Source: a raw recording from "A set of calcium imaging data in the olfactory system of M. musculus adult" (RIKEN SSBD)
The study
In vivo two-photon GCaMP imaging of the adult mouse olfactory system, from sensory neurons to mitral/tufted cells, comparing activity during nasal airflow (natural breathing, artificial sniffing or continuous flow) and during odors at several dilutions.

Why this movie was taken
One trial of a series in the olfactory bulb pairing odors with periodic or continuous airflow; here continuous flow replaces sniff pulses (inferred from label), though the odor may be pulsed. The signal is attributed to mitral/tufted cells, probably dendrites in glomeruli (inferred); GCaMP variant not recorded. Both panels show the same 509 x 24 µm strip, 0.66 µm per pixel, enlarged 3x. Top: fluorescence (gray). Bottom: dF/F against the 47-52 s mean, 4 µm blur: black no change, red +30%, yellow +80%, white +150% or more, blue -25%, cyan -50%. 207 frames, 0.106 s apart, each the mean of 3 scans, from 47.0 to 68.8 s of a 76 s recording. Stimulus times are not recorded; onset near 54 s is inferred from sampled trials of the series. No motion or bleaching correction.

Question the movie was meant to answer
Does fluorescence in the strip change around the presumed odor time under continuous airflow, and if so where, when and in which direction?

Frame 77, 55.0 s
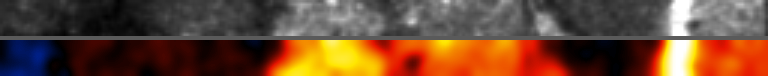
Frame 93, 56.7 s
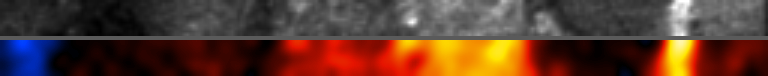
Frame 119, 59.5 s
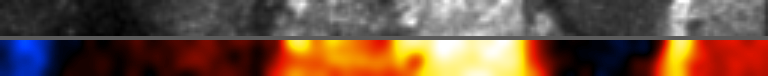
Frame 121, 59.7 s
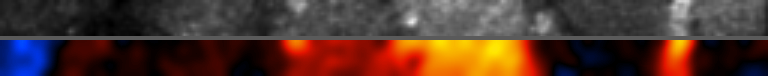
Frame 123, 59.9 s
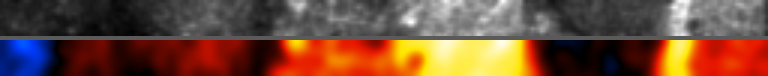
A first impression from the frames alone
One small focus builds up as its glomerulus adapts, and stays raised for seconds after the odor. Seen: the notes average over this focus. In the opening pulse (54.9-55.0 s) it is no brighter than the patch around it. From about 56.7-56.9 s it becomes the patch's most persistent hot spot. At the 59.7, 60.3 and 60.9 s troughs it stays near 40-50% above baseline while the patch falls to about 20%. After the last pulse it is still about 30% up at 61.1 s, when most of the patch is near zero. It stays visibly raised at 61.8-62.6 s while the patch is slightly below baseline, and still stands out weakly at 63.2-64.4 s. A faint spot sits there before the odor, so this is probably a pre-existing structure. Inference: a juxtaglomerular or tufted soma, or a thick process, may accumulate calcium across pulses (temporal summation, slow clearance or persistent firing) while its neighbours adapt. Two kinetics in one glomerulus would suggest that some cells hold a trace of the odor. The focus could also be a soma moving into the focal plane.

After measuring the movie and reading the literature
A cell-sized spot outlasts its glomerulus after odor
In six of six recordings of one patch of mouse smell-processing tissue, a cell-sized spot adds little of its own at the first odor pulse, grows brighter over the next pulses, and stays bright for seconds after the smell ends, when the tissue around it has already dipped below its resting level.

In six of six movies of one field, one cell-sized focus at a glomerular margin builds up over odor pulses and outlasts the neuropil beside it. This is one structure, probably in one animal, so no wider group is claimed.

In the main movie the patch answers ten pulses, 0.61 s apart, and adapts: peaks fall from 2.15 to 1.22 dF/F. The focus, about 11 um wide and cut by the strip edge, is no brighter than the patch at the first pulse. Its excess over adjacent patch is 0.005 there, then reaches about 0.2 by the fifth pulse. After the odor the patch dips to -0.16 while the focus is at +0.35, falling to +0.19 by 63.5-65 s and +0.06 at the end. The reader's observation holds, with a slightly smaller width.

Averaging and smoothing could not give tails of opposite sign. Drift is unlikely: the reference spot keeps 96-98% of its brightness, and a 2 px shift gives at most +0.09 against +0.27 to +0.77 observed. Axial motion is not fully excluded. A scaled copy of the patch fits poorly (R2 0.70-0.79); adding a slow integrator gives 0.95-0.98.

The cause is untested. A soma or thick dendrite with slow calcium is the best reading. Two results go against simple summation: linear integration over-predicts the first two pulses in all six movies, and a model fitted to Hex over-predicts the focus for Ehx about twofold after the odor. Facilitation, recruitment, inhibition or indicator non-linearity must contribute. Slow clearance cannot be told from continued firing, and the cell type is unknown. A functional 'trace of the odor' is not shown.

A second rounded structure builds up and persists in four of four Hex trials and in none of two Ehx trials. Mean patch drive is similar (0.89-1.07 vs 0.95-0.99), so it does not explain the switch. But there are few trials, its baseline is lower in the Ehx trials, and its parent glomerulus is unknown.

The record does not mention this; the source paper could not be opened. The nearest paper opened, PMC4219419, already reports adapting tufted cells alongside mitral cells and interneurons with slow-rise, slow-decay and persistently increasing responses; PMC6597857 and PMC8059884 report differing durations within a glomerulus and facilitation across inhalations. What is left is the pulse-by-pulse contrast with a cell's own neuropil and the odor switch: a new case of a known kind.

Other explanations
1. Soma moving into focus or drift (5%). For: no motion correction; strip edge cuts the focus; small depth or lateral shifts between trials (1-2 px). Against: after odor the reference spot is within about 0.5 px (up to 0.6 px in y in Hex_8) and keeps 96-98% of its brightness; a 2 px shift of the baseline gives at most +0.01 to +0.09 vs +0.27 to +0.77 observed, 6 of 6. Axial motion not fully excluded.
2. Scaled copy or low-F0 artefact (2%). Against: opposite trends and signs; raw differences agree.
3. Slow clearance or buffering without continued firing (about 40%; sub-case of the best explanation). For: leaky fit. Against: first-pulse deficit and over-prediction across odors.
4. Continued or progressively recruited firing (about 45%; sub-case). For: excess absent at pulse 1. Against: no electrophysiology; supralinear GCaMP could mimic it.
5. Hemodynamic or autofluorescence change (3%). Against: cell-sized, pulse-modulated, large.

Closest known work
Nearest, PMC4219419 (opened by passages): glomerular interneurons have slower, heterogeneous calcium decays than tufted cells; over 15 s odor, tufted cells adapt while mitral cells and interneurons include slow-rise/slow-decay and persistently increasing responses. Same: adapting vs building cells. Left as new: a margin structure against its own adapting neuropil, pulse by pulse at 0.6 s, and an odor-dependent switch in a second one.
PMC6597857 (opened by passages): PG and tufted somata of one glomerulus differ in time to peak and duration. Differs: single inhalations.
PMC8059884 (opened by passages): successive inhalations give facilitating or adapting glutamate and calcium by glomerulus and odor, including a facilitating hexanoic acid example. Differs: whole glomeruli.
PMC3578271 (opened by passages): ON, OFF and inhibited juxtaglomerular cells; OFF onset, not carry-over.
PMC5890244 (opened by passages): sister mitral/tufted cells differ in timing; first sniff only.
PMC3610170 (opened by passages): glomerular mitral/tufted calcium as summed, habituating sniff responses.
PMC6397951 and PMC13379368: opened for search terms, nothing matching.
Not opened, seen in a reference list: Matsumoto 2009 (persistent discharge of mitral cells), Patterson 2013 (odor afterimage). PMC6175855: abstract only.

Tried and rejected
Scaled copy; lateral shift up to 2 px, now 6 of 6; reference-spot position and brightness; saturation; ROI scan: a region near x 577-633 also stays raised in some trials, as broad neuropil; in Hex_1 one ROI at x 675 reached 0.38, between the two best focus ROIs, and in Hex_8 the x-280 structure ranked above the focus. Linear integration leaves negative residuals at pulses 1-2. Focus and patch are aligned within one frame. My earlier idea that stronger patch drive explains the odor switch is weakened: integrals match. Tail fits for Hex_7/8 are unreliable.

